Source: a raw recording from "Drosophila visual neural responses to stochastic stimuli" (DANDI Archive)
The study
The authors altered ion channel expression in single cell types of the fruit fly motion-detection circuit, to ask how the timing of excitatory and inhibitory inputs relates to the speed tuning of the direction-selective T4 (light edges) and T5 (dark edges) neurons.

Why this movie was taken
It is one of many recordings comparing manipulated flies with controls. By its label, this living female is a genetic control: slo overexpression transgene with no target cell type. T4 and T5 in the optic lobe carry GCaMP6f, which brightens as calcium rises; two-photon imaging, 930 nm excitation. Left: fluorescence, fixed contrast. Right: dF/F against each pixel's 25th percentile in this clip, black -100% to white +358.9%, dim pixels damped. The clip covers 0 to 59.69 s of a longer recording: 195 frames, each averaging 4 raw frames, timed at the stated 13 Hz (a series header says 3 Hz, taken as an error). Scale not recorded; the view may be rotated or mirrored. The session included random gratings, but what was shown during this clip is not stored. Horizontal stripes or uniform flicker are probably stray stimulus light. Stored frames appear motion-corrected; 106 strongly shifted raw frames were moved back, so black margins and jumps can be artefacts. Bleaching is uncorrected. The clip was not chosen for its content and may be uneventful.

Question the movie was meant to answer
Do calcium signals in T4 and T5 of this control fly change during the clip, and if so, where and when?

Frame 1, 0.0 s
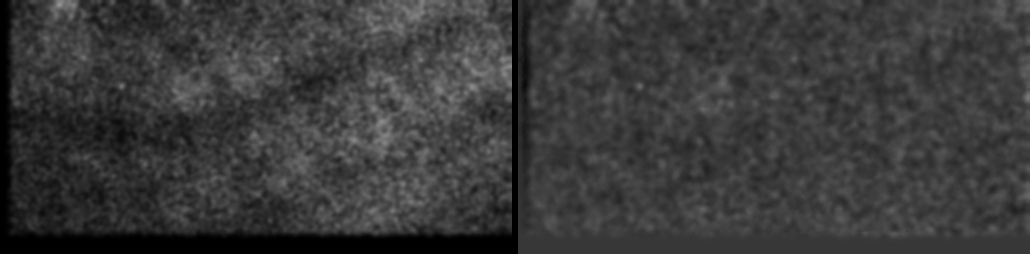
T4 and T5 neurons, the fly's first strongly direction-selective cells for light-edge and dark-edge motion, are near their resting calcium level here. The dF/F map is almost evenly close to baseline, with only faint excess in the small bright patch at the tissue's upper edge and in the clusters bordering the dark band. At this photon count, those differences could be noise.

GCaMP6f fills a dim, mottled neuropil of fine, unresolved processes, in which an oblique, weakly labelled band separates two brighter territories. That band may be a boundary between layers or neuropils, but this frame cannot identify it.

From other work, T4 dendrites lie in the medulla and T5 dendrites in the lobula. Each receives spatially offset, differently timed excitatory and inhibitory inputs, so motion in the preferred direction depolarizes the cell and opens voltage-gated calcium channels. Their axons sort into four lobula plate layers by preferred direction.

The study shifts input timing by changing channels such as Slo, a calcium-activated potassium channel that can speed repolarization. This control carries the slo transgene with no target cell type, so its circuit timing should be close to normal. Motion-driven calcium would probably appear as brief, localized rises, possibly confined to particular layers.

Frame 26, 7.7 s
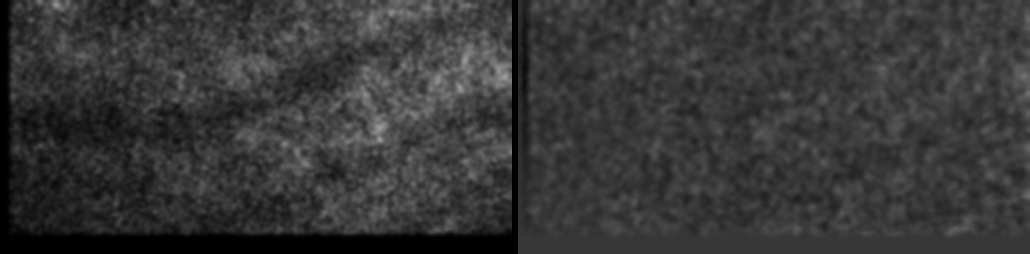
T4 and T5 stay close to resting calcium over most of these 7.7 s, after one brief local event at the very start. A compact cluster of processes in the upper territory, beside the dark band, brightens at 0.3 s to roughly 120% dF/F in its core and is back near baseline at 0.6 s. It does not return. The bands also look sharper in that one frame, so it could be a short calcium rise or a momentary change of depth. No layer or cluster shows a rise that lasts, and the bright slivers at the margins of the field, where motion correction shifts the image edge, are poor evidence for calcium entry.

A second weakly labelled band, roughly parallel to the first, shows more clearly at 1.2 and 5.2 s than at neighbouring times. The brain is probably moving slightly through the focal plane. Parallel labelled strata would suit the layered T4/T5 axon terminals of the lobula plate, but that remains a guess.

This quiet could mean no preferred motion reached these cells, or responses too small to resolve here; the unrecorded stimulus leaves both open.

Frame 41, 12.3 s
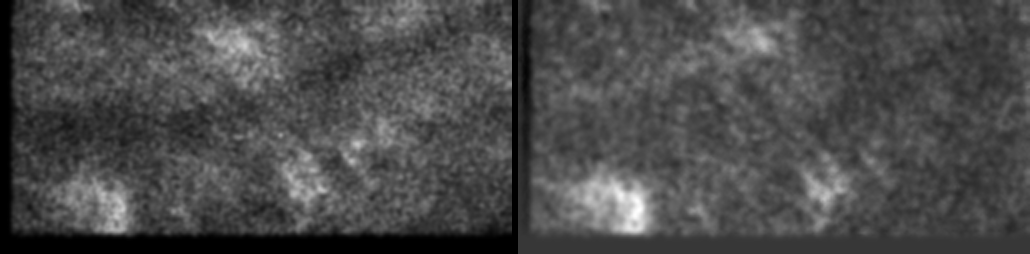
T4 and T5 leave rest with strong local calcium rises that pass in order from one group of processes to the next along the neuropil. The first cluster, at the far end of the upper territory, appears at 8.3 s and peaks near 8.9 s. A second, further along the dark band, peaks at 9.2-9.5 s as the first fades, a third beside it follows at about 9.8 s, and processes across the band peak at 10.5 s, most of the way to the opposite end. After a lull near 11.4 s, a second sequence starts at the far-end margin of the lower territory at 11.7 s. Its bright patch sits progressively further into the field at 12.0 and 12.3 s, when the upper territory also begins to brighten.

Each site is strongly raised for about one to two seconds, which fits brief calcium entry followed by clearance and GCaMP6f decay. The bands shift only slightly, far less than the activity travels, so in-plane tissue movement cannot carry it. T4/T5 neurons are retinotopically organized (PMC8769539), so an edge or grating sweeping across visual space would activate neighbouring processes in this order, although the stimulus is unknown.

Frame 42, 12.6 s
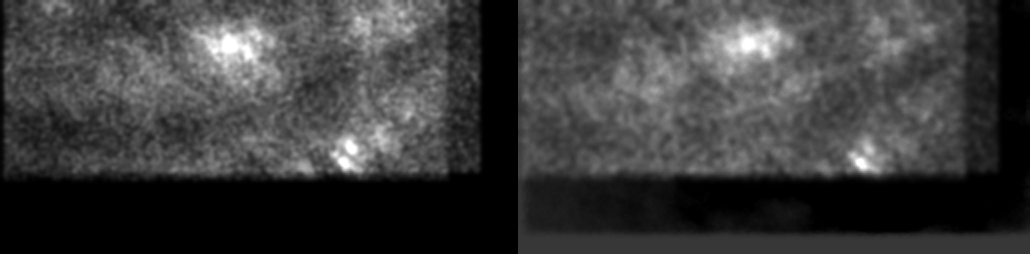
T4 and T5 calcium climbs further within 0.3 s in two places that were less active at 12.3 s: a compact cluster in the upper territory, and a pair of small spots across the dark band. Both brighten in fluorescence and dF/F, while the dark band itself stays dim. Both lie further along the neuropil than the lower-territory patch of 12.0-12.3 s, so calcium entry is probably continuing into groups of processes that serve neighbouring retinotopic positions.

The strongest patch of 12.3 s has not been shown to decay. The brain shifted strongly, and after realignment that part of the lower territory lies outside the imaged area, so its black dF/F is missing data.

The fly probably moved, which could also change focal depth and so exaggerate these rises. In motion-corrected frames, bands that stay in place do not rule out out-of-plane movement.

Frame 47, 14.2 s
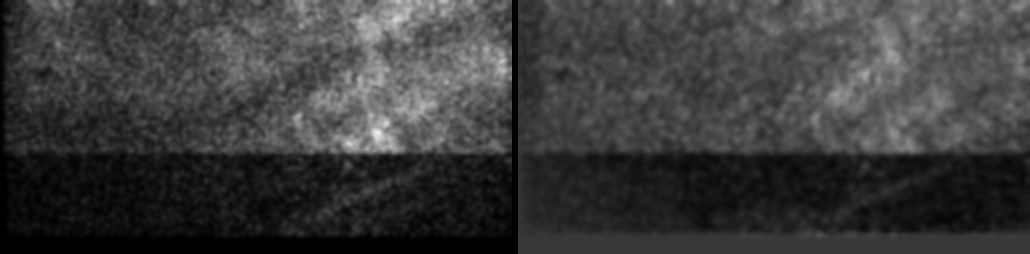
T4 and T5 calcium spreads along the neuropil, peaks and falls back within about 1.5 s, as one group of processes hands over to the next. The upper-territory cluster extends obliquely by 12.9 s, and a patch beside it, further along at the tissue edge, is strong by 13.2-13.5 s. The cluster fades first, largely gone by 13.8 s, while the edge patch outlasts it. Across the dark band, the spots merge into one cluster and their brightest point moves the same way between 13.2 and 13.5 s. The brightest cores exceed the display range around 13.2 s, so their true peaks are hidden. By 14.2 s only diffuse excess remains here.

This ordered advance on both sides of the band argues against one focus shift causing it, and probably reflects motion crossing successive retinotopic positions. Faint strands cross the dark band between active patches at 12.9-13.5 s, possibly neurites of responding cells.

The final drop coincides with the brain returning toward its original position, so refocusing may sharpen the apparent decay. The lower strip reappears dimmed by incomplete frame averaging, with a faint oblique line in it, so the fate of the 12.3 s response remains uncertain.

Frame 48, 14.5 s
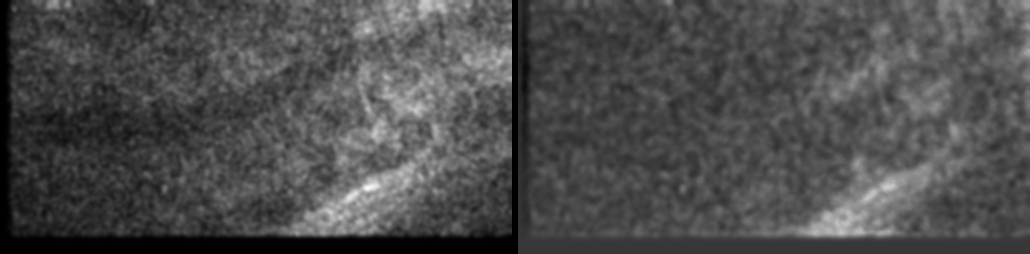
T4 and T5 calcium in the upper territory and across the dark band keeps settling, with only weak excess left in the earlier patches. In the lower territory, a sharp-edged oblique strip now stands out with a large rise above its own baseline, and probably contains active processes.

Its line was already faintly visible at 14.2 s under the incomplete averaging, so part of the jump is simply restored signal. The strip lay outside the imaged area from 12.6 to 13.8 s, while activity advanced along the territory above it, so its calcium could have risen then without being seen. The familiar bands are back within a few pixels of their usual places, which makes a large change of depth less likely, though a small one could still sharpen the picture.

The crisp, elongated bright segments differ from the diffuse patches seen so far and look like a bundle of parallel neurites. T4 and T5 cell body fibres cross the lobula plate from their somata in its cortex (PMC6797552), so a fibre bundle is one candidate, but the movie does not identify it. A smooth fade while the bands hold still would support calcium.

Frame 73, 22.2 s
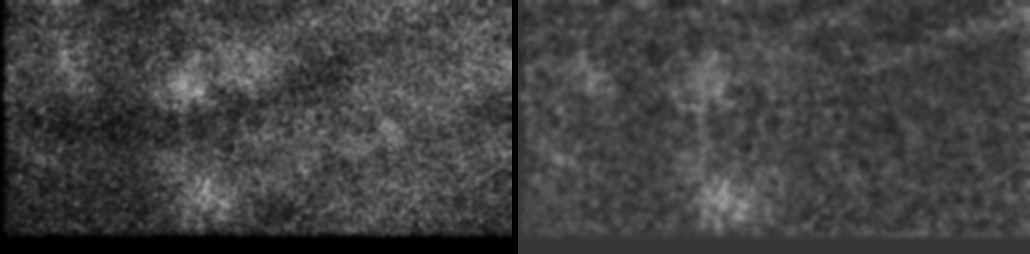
T4 and T5 finish one passage of activity by 16.6 s, stay quiet through 20.9 s, then show a new local calcium rise. The oblique strip is brightest at 14.8 s and then dims smoothly, to about half by 16.0 s and near baseline by 16.9 s. Its crisp segments soften between 15.4 and 15.7 s, so focus contributes, but this gradual fade with the bands recognizable fits calcium clearance better than a passing change of depth. Meanwhile a patch at the opposite end of the neuropil brightens, peaking at 16.0 s, so activity has advanced across the whole imaged field from the far end since 11.7 s.

A small excess remains everywhere during the quiet. It is about equal at dim and bright places, so stray stimulus light or out-of-focus glow explains it better than calcium in the labelled processes.

From 21.5-21.8 s a cluster across the dark band brightens, and by 22.2 s a compact partner directly opposite in the upper territory has joined it, with a weaker one further along. A faint strand joins the two, suggesting active neurites that cross the band, perhaps serving one retinotopic position in two strata.

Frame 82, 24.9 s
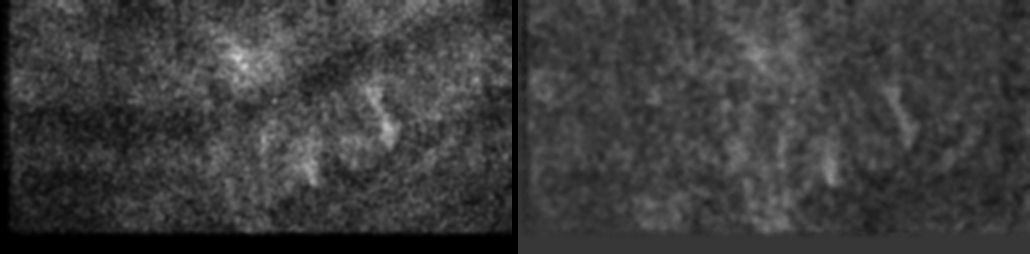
T4 and T5 complete one calcium response and begin another that moves along the neuropil. The paired clusters on either side of the dark band peak at 22.5 s, weaken by 23.1 s, leave only a trace on the far side at 23.4 s and are near baseline by 24.0 s. This decline over about a second fits calcium clearance and GCaMP6f decay after input stops.

At 24.0 s, patches on both sides of the band brighten at the far-end margin. By 24.6 s that end has returned to baseline and a new pair rises further along, weakly in the upper territory and more clearly across the band. Matched advance on both sides supports my guess that paired clusters serve one retinotopic position in two strata, with neighbouring cells now active. The direction is the same as in the sequence that began at 11.7 s.

At 24.9 s the far-side spot has weakened and spread, while the upper cluster brightens and two crisp, elongated segments stand out across the band. They could be active neurites or terminals, but the image shifted again, so smearing or a depth change is equally plausible, as for the short segment seen only at 22.8 s.

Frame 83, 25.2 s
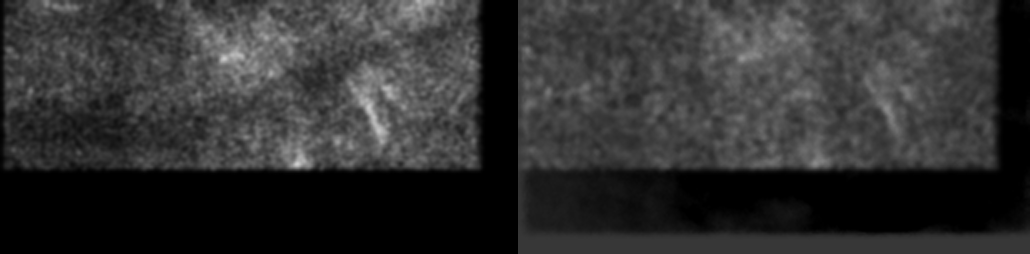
T4 and T5 show no clear new calcium rise in these 0.3 s. The upper-territory cluster has lost its bright core and become more diffuse. The crisp segment nearest the dark band is still there, now thinner and straighter with a faint second strand beside its upper end, and the other is reduced to a spot cut off by the missing margin.

Both segments and the upper cluster are displaced together in the same direction along the band, which suggests leftover brain movement rather than activity passing to neighbouring cells.

Because the longer segment survives this shift in a similar form, I now think smearing alone is unlikely. It is probably a real GCaMP6f-filled neurite or small bundle. Whether it is bright from calcium or because it has come into focus remains open, since the brain moved strongly and probably changed depth, as around 14.5 s. The black lower strip is tissue outside the imaged area, so it says nothing about falling calcium.

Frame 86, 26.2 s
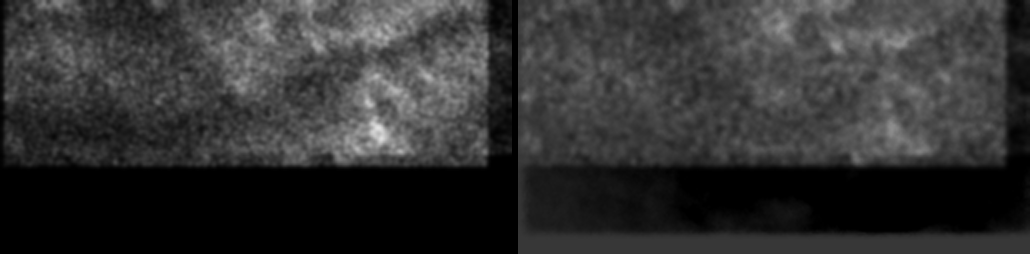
T4 and T5 calcium is probably still advancing along both sides of the dark band, although the brain is displaced and focus shapes much of the detail. The spot at the missing margin peaks at 25.5 s, further from the far end than the pair of 24.6 s, and shrinks by 25.8 s. By 26.2 s, brightness across the band has moved further again, to a compact cluster nearer the opposite end, while a streak appears along the upper border of the band. Once realigned, the bands hold their in-plane places from 25.2 to 26.2 s, so image displacement does not carry this advance. Successive activation of retinotopic neighbours fits best, as in the stronger sequence of 11.7-16 s.

The crisp segment softens into a faint hook by 25.5 s and gives way to diffuse patches by 25.8 s as the dark band sharpens. Its whole texture changes along with the band, so focus explains that particular change better than calcium does.

The margin spot is cut off, so its amplitude is unreliable. The cluster and streak are only modest in dF/F, and some of their brightness may be resting signal coming into focus.

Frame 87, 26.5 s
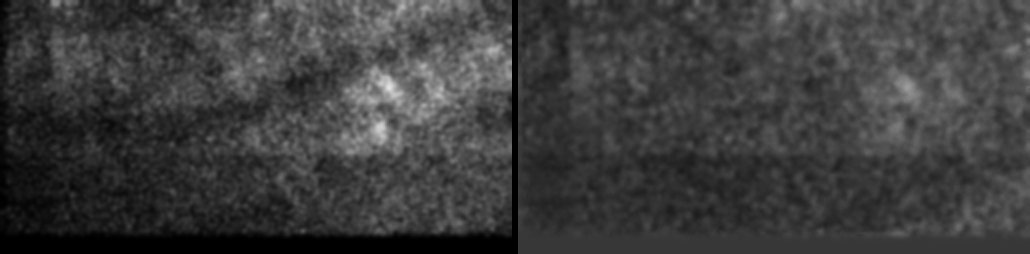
T4 and T5 activity is not simply settling: one group of processes just across the dark band is rising while the others fade. Its background-corrected dF/F roughly doubles from 26.2 to 26.5 s. The streak along the band's upper border and the diffuse excess in the upper territory weaken over the same 0.3 s. The brain also moved back toward its original position, so refocusing may contribute to both changes, but the bands had already been realigned, and one uniform focus change would not readily raise one site and lower its neighbours. The rising group lies in the line of advance seen since 24.6 s, so calcium entry at the next retinotopic position is likely.

The compact lower-territory cluster of 26.2 s is still visible in fluorescence but barely exceeds its own baseline, so it probably contains normally bright processes back in focus.

The lower strip is imaged again and shows no strong patch. Incomplete averaging still dims it, so a weak response there could be missed.

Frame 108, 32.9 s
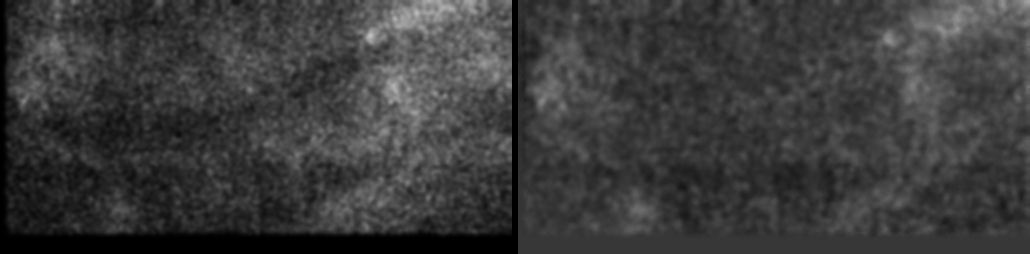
T4 and T5 finish one calcium response, rest for several seconds, then begin another from the opposite end of the neuropil. The group across the dark band peaks at 26.8 s and is largely gone by 28.3 s, while weaker patches on both sides of the band at the opposite end brighten around 27.1-27.4 s and then fade. Activity that started at the far end at 24.0 s has therefore crossed the imaged field. From 28.6 to 32.0 s, dF/F is almost flat and the bands hold their places, so these cells probably received little effective drive. The uniform excess also decays away by about 30 s, which fits stray light or out-of-focus glow ending with the stimulus or activity.

At 32.3 s a compact patch lights up at the opposite-end margin, with the bands sharp and in place, so calcium entry is much likelier than a depth change. A spot across the band follows at 32.6 s. By 32.9 s a broad streak brightens along the tissue edge, with weaker patches at the far end. The brightest sites now step toward the far end, the reverse of the earlier sequences. Motion in another direction could do this. The band blurs at 32.9 s, so focus may shape the streak.

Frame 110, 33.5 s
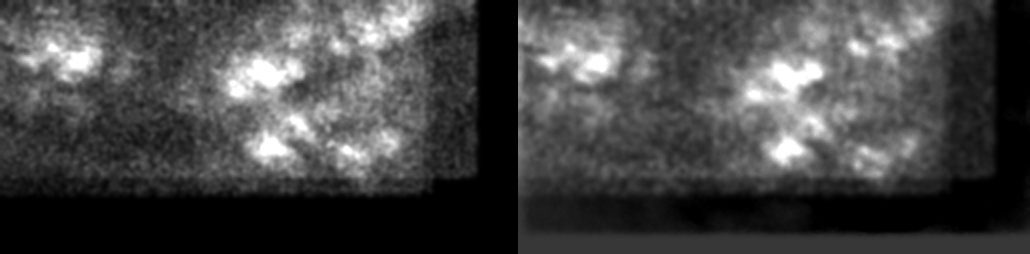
T4 and T5 now show a widespread strong calcium rise, comparable in extent to that of 13.2 s, building within about 0.6 s in several separate groups of processes. By 33.2 s the tissue-edge streak is bright, with clusters at the far end of the neuropil, in the upper territory and across the dark band. By 33.5 s the edge streak has broken into dimmer spots, while the upper-territory cluster climbs about fourfold and its partner across the band appears strongly. Apart from the far-end cluster, which rises early, the brightest sites continue to step from the opposite end toward the far end. This strengthens the case that the brightening at 32.9 s included real calcium entry.

Opposite changes at different sites are hard to produce with one uniform focus shift. Motion drive reaching several retinotopic positions at slightly different times is the likeliest cause, with calcium entering faster than it is cleared.

The growing missing margins show that the brain is still moving strongly, so tilt or depth change could exaggerate the amplitudes, and the lower strip cannot be judged. The brightest cores also exceed the display range.

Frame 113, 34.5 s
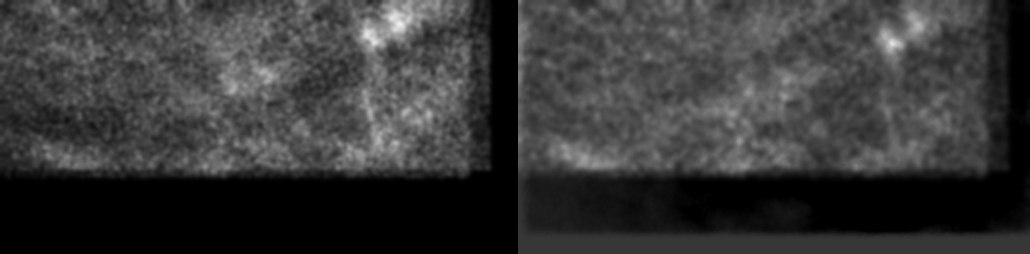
T4 and T5 activity is still at its peak at 33.8 s, then subsides within about a second, with different groups of processes recovering at different times. The upper far-end cluster fades first, at about half by 33.8 s, while the upper-territory cluster stays strong and its partner across the dark band still climbs. Those two fall by about half by 34.2 s and leave only a weak trace by 34.5 s. The 33.8 s frame shows no margin averaging at these sites, so unequal averaging does not explain the early fading. Input probably ended at different times at different positions, followed by calcium clearance and GCaMP6f decay.

The tissue-edge spots instead hold nearly steady from 33.8 to 34.5 s. A thin strand runs from them toward the fading pair beyond the band, faint at 34.2 s and clear at 34.5 s. It is probably a neurite linking strata, either holding calcium or newly in focus.

At 34.5 s a patch brightens at the lower margin toward the far end, beyond the fading pair. It is cut off, but its place continues the advance seen since 32.3 s, so it may be the next retinotopic position becoming active.

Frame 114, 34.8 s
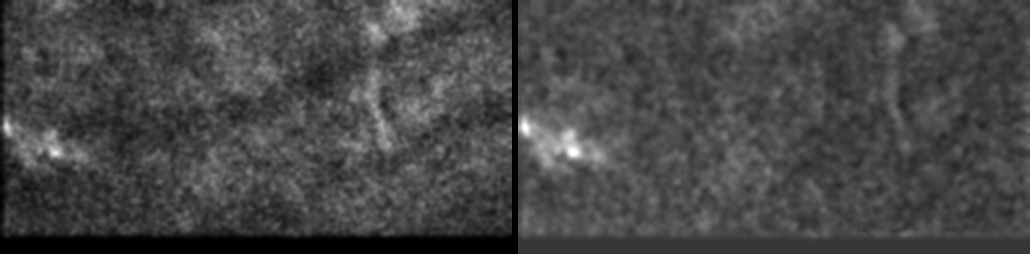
T4 and T5 raise calcium strongly in one group of processes at the far end of the neuropil, while the rest of the tissue returns toward rest. Within 0.3 s the faint patch there grows into two bright cores with a diffuse skirt, the largest dF/F in the frame. Part of this area was already imaged and only weakly active at 34.5 s, so movement into view cannot account for all of it. Fresh calcium entry fits best, as the latest step of the activity that has been passing toward the far end since 32.3 s, probably driven by motion reaching the next retinotopic position. The brain also jumped back at this moment, so a depth change may add to the amplitude.

The tissue-edge spots fade sharply, leaving weak excess. The strand crossing the dark band instead looks thicker and crisper in fluorescence, but with only modest dF/F, so better focus on a GCaMP6f-filled neurite probably explains it. The lower strip, imaged again, shows no other strong response.

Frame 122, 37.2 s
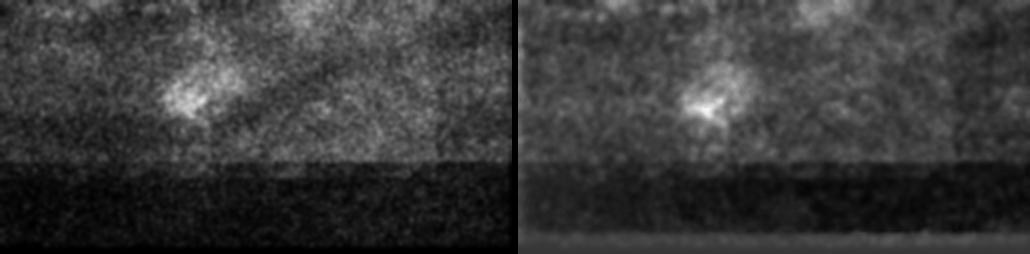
T4 and T5 activity runs on to the far end, rests for about a second, then starts again in the upper territory. The far-end response is still strong at 35.1 s but now lies at the very margin. The bands have not moved between these times, so the activity itself has passed to processes further along. It weakens at the margin by 35.4 s and is nearly gone by 35.7 s, partly because it leaves the imaged area, so this gives no clean decay. From the opposite end at 32.3 s, activity has crossed the field in about three seconds. The crossing strand breaks down to a spot by 35.1 s while its dF/F vanishes, which again suggests focus more than calcium.

By 36.9 s a compact cluster appears beside the dark band, with a weaker patch at the tissue edge. The bands have shifted only slightly and the large displacement has not yet come, so fresh calcium entry is the likeliest cause. By 37.2 s the cluster is much stronger, with a forked core of probable neurites or terminals inside a diffuse skirt. The brain has now shifted strongly, which may affect this growth, and the dim, incompletely averaged lower strip could hide a partner response across the band.

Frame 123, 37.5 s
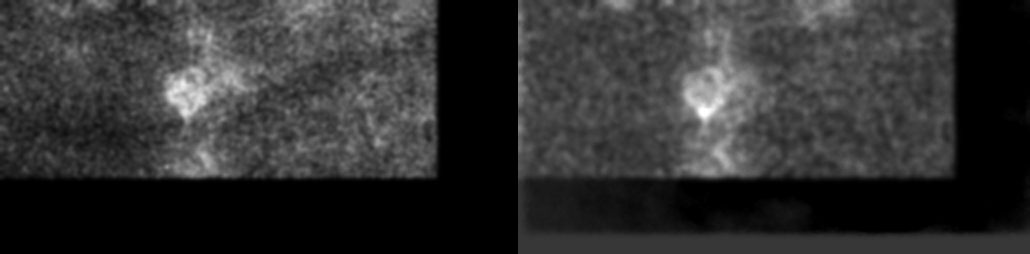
T4 and T5 hold strong calcium in the upper-territory cluster and now show a second active group across the dark band. This new patch lies directly opposite the cluster, where only a faint streak was imaged at 37.2 s, and it brightens in both fluorescence and dF/F. The hidden partner response I suggested is therefore at least partly visible, although the missing margin cuts it off. Another matched pair supports the idea that processes serving one retinotopic position in two strata are driven together.

The main cluster does not simply grow. Its forked core becomes a compact ring with a dimmer centre, its skirt contracts, and a faint strand extends toward the tissue edge. Such rapid reshaping probably comes from the brain moving to a new depth, so that a different arrangement of active neurites or terminals is in focus; calcium is unlikely to have redistributed this way. The ring could also be a cell body with little indicator in its nucleus, but one frame cannot settle that.

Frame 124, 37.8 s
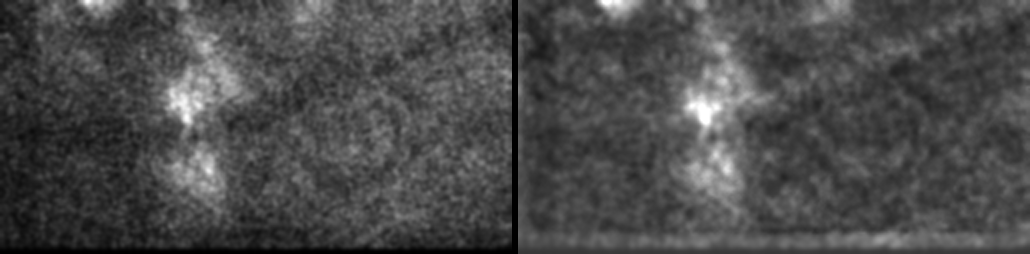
T4 and T5 keep calcium high in a matched pair of groups on either side of the dark band, and the lower partner can now be seen whole. It is a compact, diffuse-edged patch directly opposite the upper cluster, with no comparable response elsewhere in the restored lower strip. Its earlier cut-off came from the missing margin, so its apparent growth is not evidence of further calcium entry. The pair does show that drive is still confined to a narrow stretch along the band, probably one retinotopic position sampled in two strata.

The ring in the upper cluster has become a solid bright core with a broader skirt. That makes my cell-body suggestion less likely and favours changing focus through active neurites or terminals.

A spot at the tissue edge, only moderately bright before, is now strong, while its neighbour there weakens. These opposite changes hint at local calcium entry, but the spot is cut by the field edge and the brain has just shifted back, so movement into view is equally possible.

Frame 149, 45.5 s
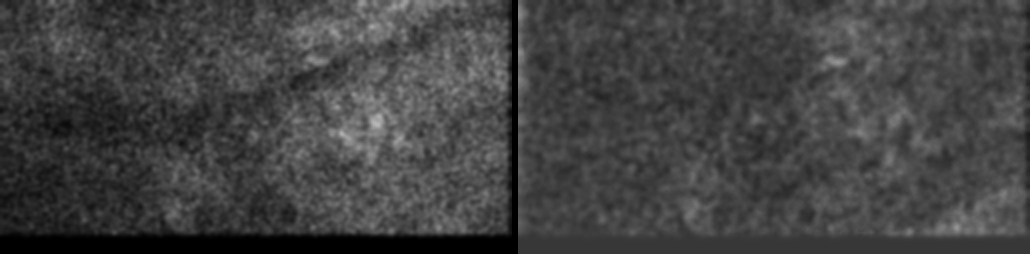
T4 and T5 hold the matched pair's calcium for about a second, let it fall together and rest, then begin further responses. Both clusters stay strong until 38.8 s, fade in parallel with a half-time of about half a second, and are at or near baseline by 40.0-40.3 s, as is the tissue-edge spot. The bands are visible throughout, so shared loss of input followed by calcium clearance and GCaMP6f decay fits well. Unlike the advancing sequences, this pair never moved along the band. The upper cluster is rounded again at 39.1 s, with a brighter rim, so a cell body with little indicator in its nucleus stays possible.

These cells then stay quiet until 43.1 s, when fine branching strands appear in the lower territory with almost no dF/F, probably neurites in focus. A compact cluster brightens near them from 44.3 s, peaks at 44.6 s and is gone by 45.2 s, a brief local response. At 45.5 s a separate weak rise starts on both sides of the band and in the lower corner at the opposite end. New motion drive is possible; the bands have moved little, but the modest amplitude and blurred second band still allow a depth change.

